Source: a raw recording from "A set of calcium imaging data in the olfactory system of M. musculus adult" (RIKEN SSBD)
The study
In vivo two-photon GCaMP imaging of the adult mouse olfactory system, from sensory neurons to mitral/tufted cells, comparing activity during different nasal airflows and during odors at several dilutions.

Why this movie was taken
It is one of a series on mixtures of amyl acetate and valeraldehyde, with periodic or continuous airflow. This trial is labelled 'AAval' 1:100000 (proportions unknown), continuous airflow instead of sniff pulses; the odor itself may be pulsed. These conditions, and the target (mitral/tufted cell dendrites in glomeruli of the olfactory bulb), are inferred. GCaMP variant not recorded. Both panels show the same 509 x 24 µm strip, 0.66 µm per pixel. Top: fluorescence (gray, lightly smoothed). Bottom: dF/F against the mean of 41-46 s, 4 µm blur; black no change, red +30%, yellow +80%, white +150% or more, blue -25%, cyan -50%. 188 frames, 0.106 s apart, each the mean of 3 scans, cover 41.0-60.8 s of a 315 s recording. Odor times are not recorded; the first of six presentations is inferred at about 48 s. No motion or bleaching correction, so drift or movement can mimic signal.

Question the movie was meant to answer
Does fluorescence in this strip change around the inferred odor time under continuous airflow, and if so where, when and in which direction?

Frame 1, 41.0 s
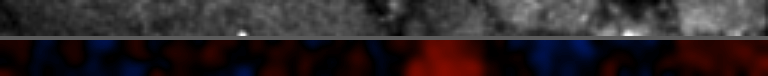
The strip probably crosses several glomeruli of the olfactory bulb, the neuropil balls where axons of sensory neurons sharing one odorant receptor excite the apical dendrites of mitral and tufted cells. Calcium entering these dendrites during excitation raises GCaMP fluorescence, so each glomerulus reports its own receptor channel, shaped by periglomerular and short-axon cell inhibition. In other work, nasal airflow itself can pattern mitral/tufted activity, probably because sensory neurons also sense mechanical force (PMC3027679, rat), and sniffing paces the bulb's input. Continuous airflow removes that pacing, so the trial asks what a very dilute amyl acetate and valeraldehyde mixture does without it, whether exciting, suppressing or leaving glomeruli unchanged.

About 7 s before the inferred odor, the tissue is already uneven in activity. Fine-grained neuropil is interrupted by darker gaps, probably juxtaglomerular cell bodies or vessels that lack the indicator. One patch just beyond the central gap, of a size that fits a glomerulus or part of one, sits roughly 10-15% above its 41-46 s mean, while its brighter neighbour is slightly below its own. The patch's sharp confinement suggests ongoing spontaneous or airflow-driven input to one glomerulus, though a single frame cannot exclude tissue movement. Elsewhere the small mixed deviations look like noise around rest.

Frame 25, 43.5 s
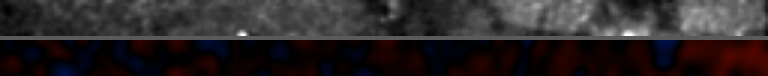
The glomerulus just beyond the central gap has fallen back to rest. Its elevation of about 10% holds for three frames, then disappears in one, within 0.3-0.4 s of the start, and does not return in this interval, so we probably caught the end of a brief, spontaneous burst of dendritic calcium. Pumps and buffers then cleared the calcium, and GCaMP followed at its own decay rate. This weakens my earlier suggestion of ongoing airflow-driven input there, since steady drive should have held the signal up. Tissue landmarks stay in place, making a large sideways shift unlikely, though a brief focus change remains possible.

The bright neuropil at the far end, beyond the second gap, wavers from about 5% below its mean to 8% above, and ends high. Its area tends to move together, as expected if its dendrites share sensory input and local inhibition, but the swings reverse too often to call a response. The broad neuropil before the central gap also lifts by about 6% at 42.9 s and relaxes by 43.2 s, so small shared events occur without odor. This is a mostly quiet, locally fluctuating pre-odor baseline.

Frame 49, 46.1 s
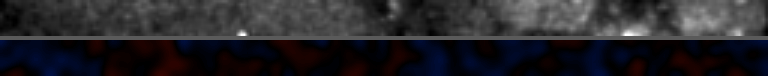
The glomeruli stay at rest, still about 2 s before the inferred odor. The far-end neuropil loses its small elevation by 43.7 s, falls to about 9% below its mean, returns to rest by 44.0 s, dips again to about 7% below near 44.7 s and about 5% below near 45.6 s, and is back around its mean by 46.1 s. Its earlier rise was therefore a passing fluctuation, perhaps a small burst of shared sensory input or slight focus movement, and not the start of a response.

The glomerulus beyond the central gap shows no second burst. It and part of its brighter neighbour dip about 5% at 44.4 s, then recover, and the first dips by a similar amount at 45.9 s. Dips this brief and small, one of them crossing a glomerular border, are more likely noise or movement than local inhibition.

Steady airflow thus drives no sustained change here. A constant tonic drive could still be present, because it would be absorbed into the 41-46 s baseline. An odor effect would have to outlast these fluctuations and follow glomerular borders.

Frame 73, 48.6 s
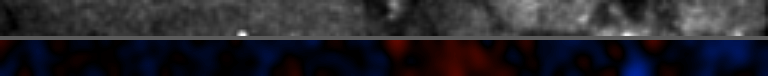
The glomeruli have not clearly responded yet, about 0.6 s past the inferred odor time. The one beyond the central gap rises roughly 5% at 46.5 s, loses that by 46.8 s, dips slightly at 48.2 s and climbs to about 10% at 48.5 s before easing to 5% at 48.6 s. That last rise is no larger than its elevation at the very start, before any odor, and is already fading, so it cannot be called an onset.

The far-end neuropil again shifts mostly as a unit, falling about 8% at 46.9 s, rising to about 11% at 47.7 s, staying slightly above its mean until 48.5 s and dropping just below it by 48.6 s. It is out of step with the other glomerulus, which fits separate local input and inhibition, though local focus changes could do the same. A faint rise at 47.8 s spans several regions, reaches about 4% in the neuropil before the central gap and is gone by 48.2 s, more like noise or movement than odor coding.

Odor delivery, receptor transduction and GCaMP's rise all add delay, and the onset time is only inferred, so a response could still come.

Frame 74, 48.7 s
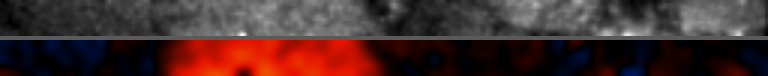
The glomerular neuropil just before the central gap switches on, giving the first change here that clearly exceeds the baseline flicker. From near rest at 48.6 s it reaches about 20-40% above its mean within one frame, over roughly 130 µm, a span that fits one large glomerulus or two adjoining ones. Calcium rising almost everywhere inside it at once suggests synchronous sensory input recruiting many mitral/tufted dendrites together, probably helped by glutamate spillover and gap junctions. A bright spot at its edge rises less, perhaps an inactive cell or a high resting signal.

The rise stops sharply at both borders, and tissue landmarks hold still, which argues against movement. Beyond the gap, the glomerulus loses its small 48.6 s rise, confirming that was no onset, and the far-end neuropil stays near rest.

Timing, about 0.7 s after the inferred odor, fits odor-driven excitation of one receptor channel without sniff pacing. A spontaneous burst remains possible until we see whether it lasts.

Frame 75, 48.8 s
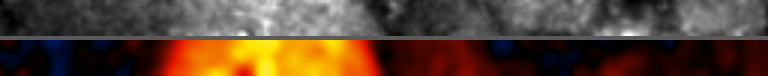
The glomerular neuropil before the central gap keeps filling with calcium, more than doubling its rise in one frame, from about 20-40% to roughly 45-85% above its mean. The second step is about as large as the first, so sensory drive is probably still recruiting or exciting mitral/tufted dendrites, although GCaMP's own lag could stretch a briefer calcium influx. The rise is strongest in a narrow central band, where synaptic input or labelled dendrites may be denser.

Both borders steepen without moving outward, so excitation is deepening within the same dendrites, not spreading into neighbouring tissue. The bright spot at its edge now climbs to about 35%, which makes an inactive cell less likely; a high resting signal may dilute its fractional change.

Beyond the gap, the next glomerulus gains only about 10%, no more than its earlier flicker. A second consecutive rise favours odor-driven excitation, but duration must still separate it from a spontaneous burst.

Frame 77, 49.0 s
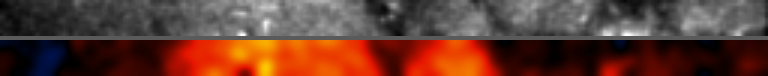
A second glomerulus, just beyond the central gap, now joins in while the first begins to fall. From about 10% at 48.8 s, it reaches roughly 30-35% at 48.9 s and 35-50% at 49.0 s across about 50 µm. The 48.8 s rise I treated as flicker now looks like the foot of this onset. The gap stays much weaker, so excitation probably arrives through a separate receptor channel rather than by spreading across. A lag of about 0.15 s could reflect receptors with lower affinity for this dilute mixture, or differences in local inhibition; in other work, glomeruli driven by one odor also start at different latencies (PMC8059884).

The first glomerulus holds near its peak at 48.9 s, then drops to about 35-60%, with its central band highest. Its drive has probably weakened, perhaps through periglomerular inhibition, while calcium is cleared. Within the second gap, a small spot beside the bright cell, perhaps a process or cell body wired to another glomerulus, also rises about 20%. Staggered, opposite changes within stable borders argue against movement. Several responding sites favour odor, although the second glomerulus also showed high pre-odor activity. The far-end neuropil stays near rest.

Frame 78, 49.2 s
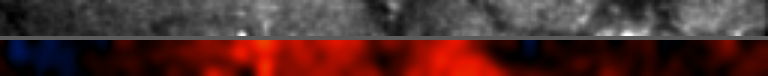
Both glomeruli are now losing calcium together, so the excitation is turning out to be brief. Within about a tenth of a second the first falls from 35-60% to roughly 15-25% above its mean over most of its width, with only its central band still near 30%. Its flank farthest from the gap drops most, to about 15% or less, so dendrites there may receive weaker input, or belong to an adjoining glomerulus. The second, recruited later, slips from 35-50% to about 25-30% and now exceeds the first.

Sensory drive has probably dropped sharply, perhaps helped by periglomerular inhibition, leaving pumps and buffers to clear the calcium. Such a fast, shared fall is quick for GCaMP, so a slight focus change may contribute, although the far-end neuropil stays near rest.

A burst lasting about 0.4 s fits a phasic odor onset, but also leaves a spontaneous burst open. Continuous airflow has not produced sustained excitation so far.

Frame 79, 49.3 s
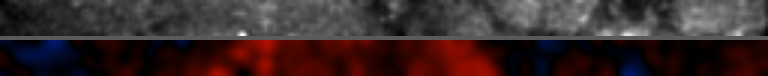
Both glomeruli keep clearing calcium, with no sign of renewed drive. The first falls from about 15-25% to roughly 5-10% above its mean over much of its width, and its central band from near 30% to about 15-20%. Its dendrites nearest the gap lose more than half of their remaining rise. The second slips from 25-30% to about 10-20%, so it stays slightly above the first, as expected from its later start.

In the first glomerulus this step down is smaller than the last, as expected when input has largely stopped and pumps and buffers remove what is left. The central band probably lasts longest because it started highest. Losing roughly half the signal in a tenth of a second is still fast for many GCaMP variants, so a slight focus change may add to it. The brighter neighbour sits at rest, and the few small dips elsewhere are within flicker, so no lateral inhibition is visible.

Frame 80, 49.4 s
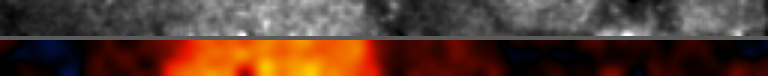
The first glomerulus fires again, so its sensory drive had not ended for good, as I suggested at 49.3 s, but only paused. In a single frame its dendrites jump from about 5-10% to roughly 35-65% above their mean, a steeper step than the first onset, although that one may have begun partway through a frame. The same span of about 130 µm lights up between the same borders. Its far flank, which had faded nearly to rest, rises with the rest, so those dendrites probably share its input. The bright edge spot again lags.

The second glomerulus keeps falling, to about 10%, and the far-end neuropil stays near rest, so whole-field movement is unlikely.

The two onsets are about 0.64 s apart. Repeated bursting could reflect pulsed odor, residual breathing-linked input or intrinsic bursting of external tufted cells, but two events do not establish a rhythm. Whether the second glomerulus follows after its earlier lag will test this.

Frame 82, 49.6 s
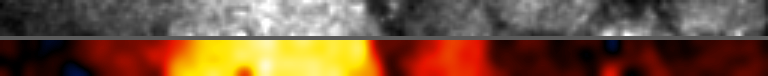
The second glomerulus follows the first again, passing the test I set at 49.4 s. Its calcium stays near 10-15% above its mean at 49.5 s, then reaches roughly 30-40% at 49.6 s, about 0.15 s behind the first, as in the opening burst. A repeated lag and order suggest a shared recurring drive reaching two receptor channels of different sensitivity or inhibition. Spread from the first is less likely, since the gap between them stays much weaker.

The first glomerulus climbs to about 80% by 49.5 s and then gains more slowly, to 80-105% over most of its width at 49.6 s, as if calcium entry were coming into balance with clearance. This exceeds its first peak of 45-85% by more than the residual 5-10% would add, so its dendrites are probably driven harder, perhaps because odor is still accumulating at the receptors.

Tissue on its far side rises only about 15%, possibly out-of-focus light. The small spot in the second gap also rises again, to about 25% at 49.5 s, while the far-end neuropil stays within flicker. Repeated, ordered bursts favour rhythmic input, from residual breathing or pulsed odor, over independent spontaneous firing.

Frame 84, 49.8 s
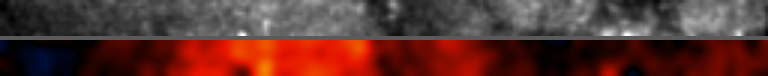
The first glomerulus ends its second burst, which was about as brief as its first. It falls from about 80-105% above its mean to roughly 50-70% at 49.7 s and 25-40% at 49.8 s, with the central band still highest near 45%. Its drive has probably dropped again, leaving calcium clearance to dominate. Tissue on its far side fades in parallel to 5-10%, supporting out-of-focus light or weakly shared input there.

The second glomerulus lags once more, holding at about 30% through 49.7 s before slipping to about 20%. It reaches less than its earlier 35-50%, although the first glomerulus responded more strongly. Odor accumulation alone, which I suggested at 49.6 s, therefore does not explain both; adaptation or lateral inhibition through short-axon cells might restrain the second.

The far-end neuropil stays about 10% up, within its usual flicker, although tissue around the second gap is raised by a similar amount, so weak input or scattered light may reach both. If the roughly 0.64 s rhythm is real, the first glomerulus should fire again near 50.0 s.

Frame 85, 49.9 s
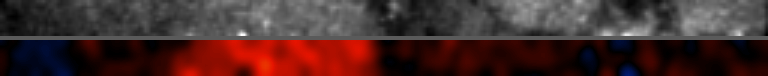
The second glomerulus is now almost back at rest, while the first still holds calcium from its second burst. The second falls from about 20% above its mean to 5-10%, a loss of more than half in one frame. The first slips only from 25-40% to roughly 20-25%, and its central band now stands out little.

If both express the same indicator, its decay alone cannot explain this difference. The first glomerulus probably still receives some sensory input, or is clearing a larger calcium load. It also declines more slowly than after its first burst, when it roughly halved per frame, which favours lingering drive. In the second, input has probably stopped, perhaps with help from local inhibition.

Weak signals in the surrounding tissue and far-end neuropil also drop by several percent, so a small focus change may add to the second's fall. No third burst has begun; if one comes near 50.0 s, the first glomerulus will start it from a higher level.

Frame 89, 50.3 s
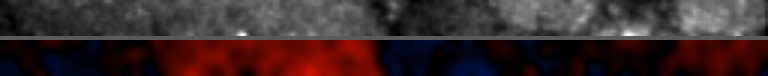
The first glomerulus does not fire a third full burst, but it stops falling just when one was due. Its calcium is about 22-23% above its mean at 49.9 and 50.0 s, with dendrites in the half nearer the gap gaining a few percent, then eases through 20% at 50.1 s to about 14% by 50.3 s, across the same span and within the same borders. The pause comes about 0.64 s after the second onset, so a much weaker third volley is possible and the rhythm proposed at 49.8 s is neither confirmed nor excluded. After its first burst the glomerulus roughly halved with each frame, so the slow slide that follows supports the lingering drive suggested at 49.9 s. Sensory input is probably now weaker and less synchronized, although slow clearance of a larger calcium load could contribute.

The second glomerulus is back at rest by 50.0 s and ends only about 2% below its mean, too little to call an inhibitory undershoot. The far-end neuropil dips slightly at 50.1 s and is about 8% up at 50.3 s, also within its usual range.

A response limited to two strong bursts remains the simplest description.

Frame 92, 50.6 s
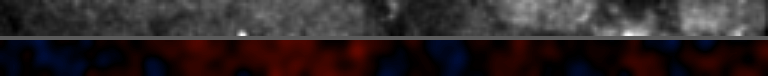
The first glomerulus is finally returning to rest, its weak, lingering drive apparently running out. Its calcium slides from about 14% above its mean to roughly 11% at 50.4 s and 5-10% by 50.6 s, with no new burst. The signal fades across the whole width, as expected if shared sensory input is ebbing and pumps are clearing what remains in the mitral/tufted dendrites. This decline is gentler than the halving per frame after the first burst, so input probably tapers off, although slow clearance alone could look similar.

The second glomerulus stays within about 2% of rest, so it gives no sign of an inhibitory undershoot. The far-end neuropil loses its 8% rise by 50.4 s, confirming another fluctuation.

So far, the response amounts to two bursts and a fading tail over about 1.9 s, but whether the odor is still present is unknown.

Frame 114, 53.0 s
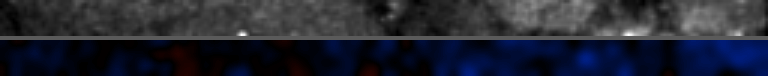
The first glomerulus finishes its slow return to rest without another burst. Its calcium is still about 4-5% above its mean at 51.1 s, thins to about 2% by 51.8 s and is at baseline from about 52.2 s. The tail therefore outlasts the end I suggested at 50.6 s by a second or more, probably through weak residual input or slow calcium clearance, although the last few percent are within noise. Either the odor has gone, or its receptors and local inhibition have adapted to it.

The second glomerulus starts to run low: it dips about 8% at 52.1-52.3 s, recovers by 52.5 s, dips again at 52.7 s and is about 4% low at 53.0 s. So intermittent a dip does not establish inhibition. The far-end neuropil also alternates, about 10% low at 51.2 s, near rest by 52.1 s and about 8% low at 53.0 s. At 53.0 s nearly all the tissue beyond the central gap is low, crossing glomerular borders, which fits a slight focus change or bleaching better than odor-specific suppression. Widespread inhibition would have to persist to be credible.

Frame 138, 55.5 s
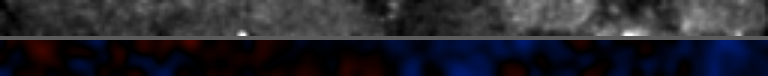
The first glomerulus may reactivate very weakly after about two seconds near rest. At 54.1-54.2 s its calcium is roughly 5% above its mean across most of the span of its bursts, then wanders within about 4% of its mean until 55.5 s. This is far below the earlier bursts and no larger than the small rise seen at 42.9 s before any odor, but the whole glomerulus moves together, suggesting a small shared sensory input to its mitral/tufted dendrites. Spontaneous sensory firing is enough to explain it, and residual odor is not required.

The second glomerulus does move afterwards, climbing from about 11% below its mean at 54.0 s to 5% above it at 54.6 s, roughly 0.3 s behind the first. That repeats the order of the bursts, with a longer lag and at the level of flicker, so a shared drive is possible but unproven. It is 4-6% low again by 55.1 s.

Beyond the central gap, signals still average slightly low, but the dips come and go: the far-end neuropil is about 11% down at 53.8 s and slightly above rest by 54.8 s. At 53.4 s tissue before the gap is also slightly low. Such shifting dips still favour focus changes, perhaps with bleaching, over odor-specific suppression.

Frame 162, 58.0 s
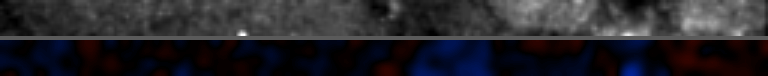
The first glomerulus is back at rest, and the weak rise around 54.2 s did not build into another burst. It reaches only about 3% above its mean at 55.8 s and is within 1% by 58.0 s, so its mitral/tufted dendrites probably receive no strong shared input now.

The second glomerulus tends to sit slightly low: it is near its mean at 56.1-56.4 s, 8-10% down at 57.2-57.4 s and about 6% down at 58.0 s, when the dip stops at its borders. Since 52 s it has averaged about 3% below its mean, and its brief pre-odor elevation raised the baseline by less than 1%, too little to explain this. Less sensory input or mild local inhibition could; in other work, suppressed mitral/tufted calcium usually comes with reduced glutamate input rather than inhibition alone (PMC8059884). The recoveries in between, the dim tissue and possible focus drift keep suppression only tentative.

The far-end neuropil swings from about 7% low near 55.9 s to about 5% up at 56.3-56.4 s, down 9% by 56.6-56.7 s, and slightly up at 58.0 s. Its returns above baseline argue against uniform bleaching as the cause of its swings, leaving independent local fluctuations or focus changes.

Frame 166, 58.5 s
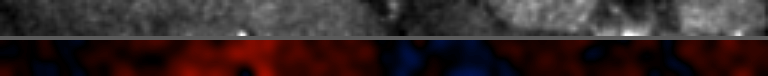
The first glomerulus is probably being weakly reactivated about 10 s after the inferred odor. Its dendrites are at rest at 58.2 s, rise about 6% together at 58.3 s, hold there, and reach about 9% at 58.5 s, with 10% in the half farther from the central gap, 14% in the central band and 7% nearer the gap. A stepwise rise within the familiar span suggests shared sensory input. Yet it is far smaller than the first burst, which gained about 30% in one frame, so fewer or less synchronized sensory neurons are probably firing. The bright edge spot lags as before.

The uneven strength hints at regional input or two adjoining glomeruli. Spontaneous firing or residual odor could drive it.

The second glomerulus eases from about 6% below its mean to 1-2% below, weakening the case for sustained suppression, and shows no burst. The brighter neighbour and far-end neuropil are also up about 5%, so a slight focus change may contribute. The next frames must show whether this grows into a burst.

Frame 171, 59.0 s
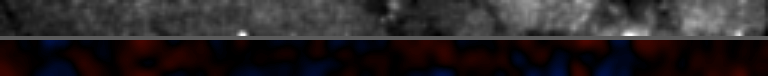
The first glomerulus ends its weak reactivation without bursting, which answers the question left at 58.5 s. Its calcium peaks at about 10% above its mean at 58.6 s, highest at about 17% in the central band that also led the earlier bursts, then eases to roughly 7% at 58.7 s, 4% at 58.8 s and rest by 59.0 s. A rise and fall within about 0.7 s, in familiar dendrites, fits a small volley from a few sensory neurons followed by calcium clearance. It is about twice the weak event near 54.2 s, so spontaneous or breathing-linked firing now seems at least as likely as residual odor.

The second glomerulus recovers from slightly below its mean to about 6% above at 58.9 s, roughly 0.3 s after the first's peak, further weakening the case for unbroken suppression. It also followed the first near 54.2 s, so a weak shared drive with the same order is possible. Its brighter neighbour and the far-end neuropil are raised by similar amounts then, so shared fluctuation or slight focus change is as likely.

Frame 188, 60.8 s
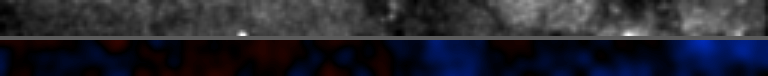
The first glomerulus shows a third weak rise, so its mitral/tufted dendrites probably keep receiving small shared volleys. Calcium is roughly 5% above its mean from 59.2 s, reaches 6-7% at 59.8-59.9 s with about 12% in the central band, then fades to about 1% by 60.8 s. The rise stops at the central gap while the second glomerulus is about 3% low, although the brighter neighbour also rises 5-7%, so focus may contribute.

The second glomerulus dips about 4% at 59.6 s, recovers by 60.2 s and ends 6-8% down. The far-end neuropil goes from about 5% high at 59.9 s to about 9% below its mean at 60.8 s, no deeper than its dips near 53.3 and 53.8 s. Inhibition, lost input or focus could explain this, but the clip ends before persistence can be judged.

Overall, the two glomeruli flanking the central gap were briefly excited from 48.7 s, probably by odor without sniff pulses. The second then averaged about 3% below its pre-odor level, a tentative suppression at most, and one presentation cannot exclude spontaneous bursts.

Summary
Each olfactory bulb glomerulus pools sensory axons carrying one odorant receptor, and their glutamate release excites mitral/tufted dendrites, whose calcium entry GCaMP reports. From 41 to 48.6 s the strip was mostly quiet apart from local flicker of a few percent and a glomerulus beyond the central gap that stood about 10% up at 41.0 s and again at 48.5 s. At 48.7 s the glomerular neuropil before the gap, possibly two adjoining glomeruli, was abruptly excited, averaging about 60% above its mean at 48.8 s. The glomerulus beyond the gap followed about 0.15 s later, reaching about 40%, and a small spot in the second gap rose about 20%. Both glomeruli faded by 49.3 s, then fired again: the first from 49.4 s, reaching 80-105%, the second at 49.6 s, reaching 30-35%. Sensory drive probably came in two brief volleys, with calcium clearance dominating between them. The second was at rest by 50.0 s; the first paused near 23% at 50.0 s, perhaps through a weak third volley, and reached baseline by about 52.2 s. Weak rises of about 5, 10 and 7% followed in the first near 54.2, 58.6 and 59.9 s, without another burst.

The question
The movie largely answers this. Fluorescence rises soon after the inferred odor time, in the two territories flanking the central gap and a small spot in the second gap. The frames from 48.7 to 49.0 s show the first burst and 49.4 to 49.6 s the second. Landmarks that move less than about 0.2 µm in the plane, staggered onsets and a far-end neuropil within flicker argue against movement. The direction is excitation. Afterwards the second glomerulus averages about 3% below its pre-odor level from 52 s, and about 4% below in another continuous-airflow trial of the mixture (labelled 'VALaa'), but dips are intermittent and focus drift is uncorrected, so suppression is tentative. Odor as the cause is probable: that trial and a periodic one show the same two territories bursting in the same order at nearly the same time. Odor times remain unrecorded. In the periodic trial most regions also follow the 0.6 s sniff before odor, a rhythm missing under continuous airflow, so steady flow appears to remove sniff-locked activity but not the odor bursts.

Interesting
1. The first territory burst twice, about 0.64 s apart, despite continuous airflow. The spacing was about the same in the other continuous trial and close to the 0.6 s artificial sniff, and a smaller third rise is clear in the periodic trial, faint in the continuous ones. Pulsed odor or residual breathing could cause this; external tufted cell bursting fits less well with such repeatable timing. I am confident of two bursts and fairly confident of the spacing. Recording respiration and odor concentration across all six presentations would test the source.

2. The second glomerulus lagged by about 0.15 s both times, and by 0.13-0.19 s in the other two trials. Lower receptor affinity could explain this, and glomeruli driven by one odor do differ in onset latency (PMC8059884). Its second peak was weaker here and in the other continuous trial, perhaps through adaptation or short-axon cell inhibition; the first's stronger second burst was not seen in the other trials. The lag is convincing, the mechanism a guess. Single-odor dilution series, sensory axon imaging and silencing of short-axon cells could separate these.

3. The first territory outlasted the second by up to about 2 s and later showed weak rises. Lingering odor, spontaneous sensory firing or recurrent excitation could sustain it. I have low confidence: a 6% rise also occurred at 42.9 s before odor, and the tail was much weaker in the other trials. Blank trials, motion correction and nostril closure would test this.

